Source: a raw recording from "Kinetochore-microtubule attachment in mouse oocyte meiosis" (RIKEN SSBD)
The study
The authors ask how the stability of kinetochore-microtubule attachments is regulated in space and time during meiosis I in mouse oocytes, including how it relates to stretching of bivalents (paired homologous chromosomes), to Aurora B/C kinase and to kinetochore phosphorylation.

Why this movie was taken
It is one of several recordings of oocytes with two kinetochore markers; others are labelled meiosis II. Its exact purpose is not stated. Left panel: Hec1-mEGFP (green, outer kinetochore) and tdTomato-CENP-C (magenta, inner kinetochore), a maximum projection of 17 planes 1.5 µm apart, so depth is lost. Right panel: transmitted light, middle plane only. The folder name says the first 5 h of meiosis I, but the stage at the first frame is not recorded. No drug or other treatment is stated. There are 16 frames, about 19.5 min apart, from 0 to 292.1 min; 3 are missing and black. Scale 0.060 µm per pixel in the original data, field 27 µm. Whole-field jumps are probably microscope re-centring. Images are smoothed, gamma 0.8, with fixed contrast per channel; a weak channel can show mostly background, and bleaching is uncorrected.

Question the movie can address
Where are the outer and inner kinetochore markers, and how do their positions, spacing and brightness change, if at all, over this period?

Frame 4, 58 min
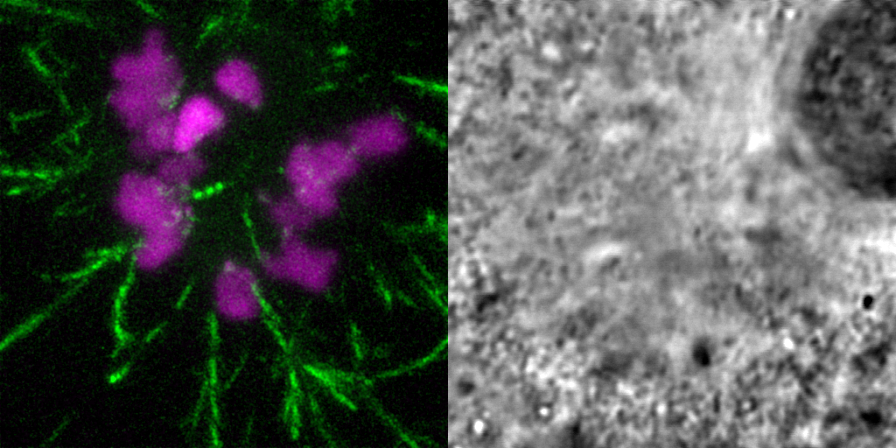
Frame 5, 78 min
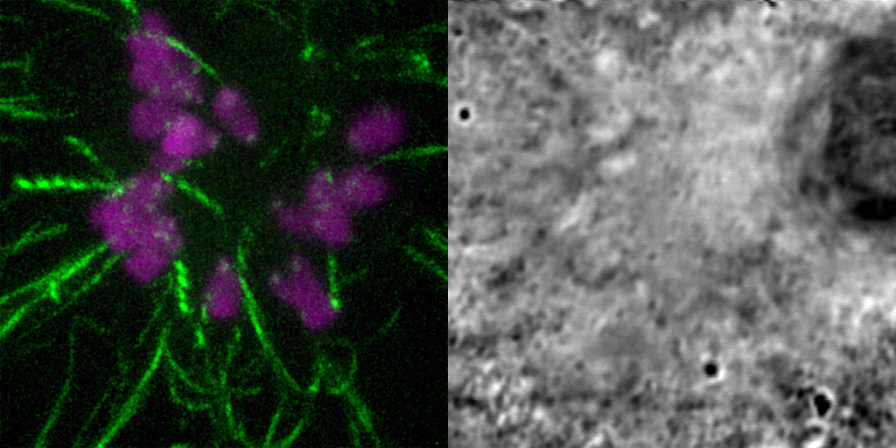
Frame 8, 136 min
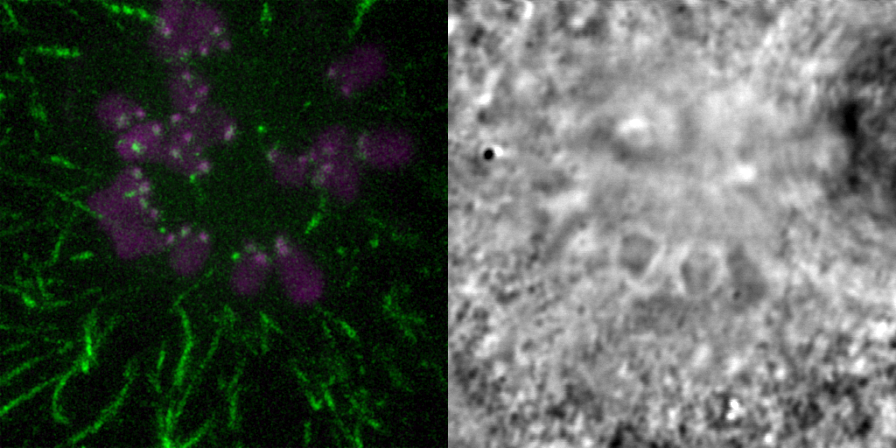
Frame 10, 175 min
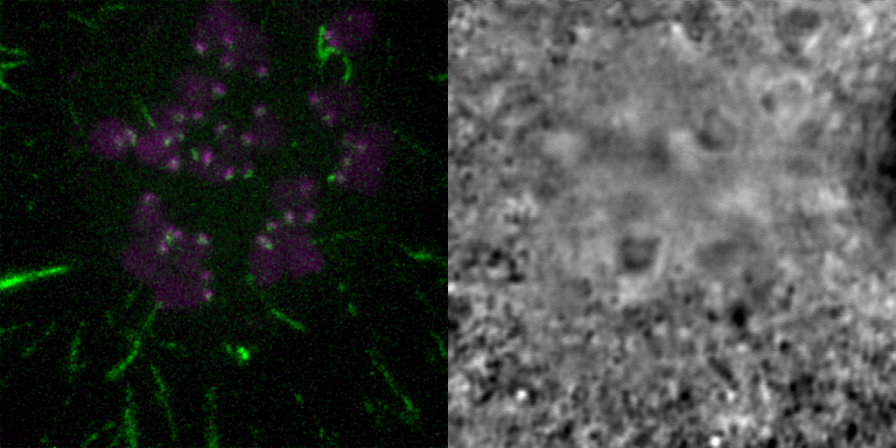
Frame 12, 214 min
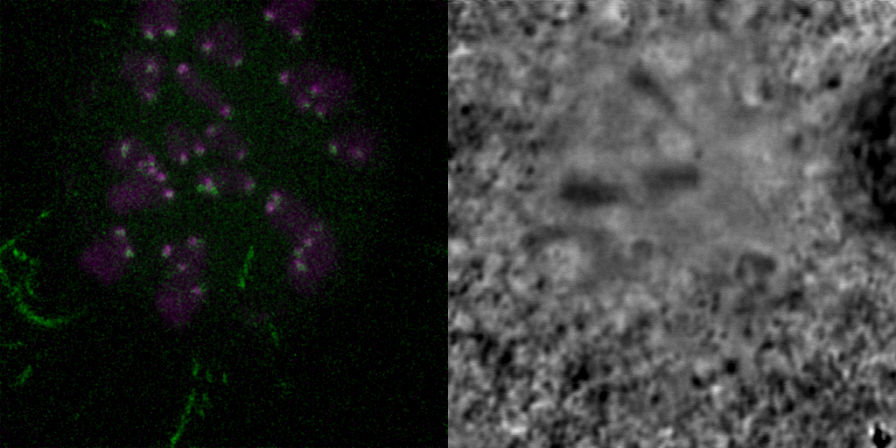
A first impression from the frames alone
Hec1 marks bright filaments in the cytoplasm but only a smooth haze where the spindle should be. Seen: from 58 to 175 min bright Hec1 filaments run roughly radially outside the chromosome ring and mostly stop at its outer edge. The interior has faint haze, with only a few short filaments at 58-78 min. Known: mouse oocytes build a microtubule-dense spindle around the chromosomes after envelope breakdown, and Aurora phosphorylation of the Hec1 tail lowers microtubule affinity. Inference: if the filaments are microtubules, Hec1 coats those far from chromosomes yet does not form bright filaments on those near them. A chromosome-centred Aurora B/C activity could create such a zone, so the expressed Hec1 might act as an accidental sensor of the phosphorylation gradient the study asks about. Alternatives are fine, short-lived spindle fibres that blur into haze, coating of only stable bundled microtubules, or competition from spindle proteins.

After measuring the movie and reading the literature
Hec1 threads are sparser in the growing spindle
In four filmed mouse oocytes carrying green-tagged Hec1, bright Hec1 threads were already present while the nucleus was intact and were afterwards usually sparser among the chromosomes, where a smoother Hec1 haze appeared; what the threads are made of and why they are sparser there was not tested.

What cannot be tested comes first: no movie has a tubulin channel, an Aurora inhibitor or a Hec1 tail mutant. What the Hec1 filaments are, and why they are sparser near chromosomes, remains inference.

What is seen: in post-breakdown frames with enough filaments to compare, traced density was lower inside the chromosome zone than 1-6 µm outside in 28 of 29 frames from four oocytes: 10/10 in L11, 6/7 in L25, 7/7 in L5 and 5/5 in L4, one a near tie. In L11 it was 0.140 against 0.322 µm/µm² at 58 min. Outside filaments pasted inside were recovered at 83-97%, so filaments that bright would have been found; fainter ones are untested. A Hec1 haze fills the zone. Filaments pointed toward the chromosome centre in 20 of 29 frames (p<0.05, uncorrected), strongly in L11 and L5 but in 1 of 5 in L4, and in 0 of 5 intact-nucleus frames.

Against a strict zone: inside density was higher in L25 frame 4 (ratio 1.87) and equal in L4 frame 4. L5 kept bright rods among chromosomes to 273 min. L25 frames 12-15 had filaments over or at the zone, with ratios of 1.6-6 on few filaments. Filaments were almost all lost in three of four oocytes; L5 kept about half its traced length.

The first reader missed that filaments already exist while the nucleus is intact, in 4 of 4. The simplest reading, about 55%, is that expressed Hec1 coats pre-existing cytoplasmic microtubules, the growing spindle displaces most of these bundles, and Hec1 on fine spindle fibres blurs into haze. The granule-poor area in transmitted light broadly overlaps the zone, though its edge is gradual.

A kinase zone, about 10%, is neither tested nor excluded. In its favour, a meiosis II filament is dimmer over the spindle margin; against it are the L5 rods and the inside haze. Meiosis II has too few filaments for a count: two of three movies show a few outside, one none.

Maximum projection can place out-of-plane filaments inside the zone, so it would not by itself create the deficit, but with smoothing and 1.5 µm planes it could produce the smooth haze.

The nearest opened paper, PMC5778756, reports interphase microtubule clumps persisting into metaphase when MAP7 is not inactivated. What may be new is only the description for tagged Hec1 in four oocytes. The source paper was not readable beyond its abstract and may mention it. This is mainly a caution for Hec1-GFP imaging.

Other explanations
(1) Chromosome-centred Aurora B/C, or spindle Aurora A, lowers Hec1 affinity: about 10%. Test needed: Aurora inhibition and 9A/9D; not runnable. For: the zone is centred on chromosomes; Aurora phosphorylation of the Hec1 tail is established (review); the MII L25 filament is dimmer over the spindle margin (0.19-0.25) than outside (0.35-0.47) in frames 18-21. Against: Hec1 haze is higher inside; bright rods persist among chromosomes in L5; the L25 overlay is still well above haze (0.03). Depth unknown in both, so not excluded.
(2) Cell-cycle release or disassembly (Cdk1 and others): plausible for the loss (3 of 4), does not by itself give the spatial difference. Untested.
(3) Competition from spindle microtubule-binding proteins, or dilution of Hec1 over many microtubules: about 20%; overlaps with the best explanation. Untested.
(4) Filaments are Hec1/Nuf2 polymers or another cytoskeleton: about 12%. Loops and beaded bright bundles keep this open.
(5) Display, bleaching or detection artefact for the inside/outside difference: under 3% (83-97% recovery, 4 oocytes). Bleaching as sole cause of the loss is not supported, since surviving filaments stay bright, but the tracer selects bright pieces, so this is only partial evidence.

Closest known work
Nearest opened: PMC5778756 (passages). In HeLa cells interphase microtubules are lost around nuclear envelope permeabilisation, and failure to inactivate the stabiliser MAP7 leaves interphase microtubule clumps into metaphase. Same: an interphase array outlasting M-phase entry beside a microtubule binder (if these filaments are microtubules). Differs: MAP7, somatic cells, tubulin imaged.
PMC3659288 (passages): in GV mouse oocytes most Hec1 lies outside the nucleus and reaches kinetochores after breakdown. Differs: no filaments or spindle-poor zone in passages read.
PMC7253481 (passages) and PMC12214816 (passages): NDC80/NUF2 constructs in mouse oocytes; no cytoplasmic filaments in passages read.
PMC10041653 (passages): NDC80 phosphorylation by Aurora A-TPX2 at attached kinetochores in HeLa; does not test free Hec1.
PMC7054225 (passages): review of Hec1 tail phosphorylation. PMC3030568 (passages): tagged Hec1 in HeLa at kinetochores.
LEFT AS NEW: only the descriptive point that tagged Hec1 labels filaments in oocytes from before breakdown, sparser in the chromosome zone afterwards (4 oocytes). It may already be in the unread source paper.

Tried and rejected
- First orientation estimate suggested random orientation; it had no positive control and was replaced by the structure-tensor estimate.
- 'Filaments first arise from the spindle': rejected, as they precede breakdown in 4 of 4 MI movies.
- 'Haze hides filaments': rejected only for filaments of outside brightness.
- Strict exclusion: rejected (L5; L25 frame 4 and frames 12-15; L4 frame 4).
- My earlier dismissal of all late L25 ratios as false kinetochore traces was too strong: some are real filaments over the zone.
- My earlier statements that filaments disappear in general, and that filament and granule zones match, were narrowed (L5 keeps 127 µm; the edge is gradual).
- PROJECTION: the views are maximum projections of 17 planes 1.5 µm apart (about 24 µm deep). Filaments above or below the spindle are added to the inside, so projection can create overlap but would not by itself create the inside deficit. Coarse planes, smoothing and projection could turn fine spindle fibres into a 'smooth haze', so the smoothness is not evidence that fibres are absent. Background clipping exaggerates the haze contrast. Missing frames (3 of 16 in L11) and 19.5 min steps hide transitions but not the repeated difference.
- A check failed and a check was refused over quota.

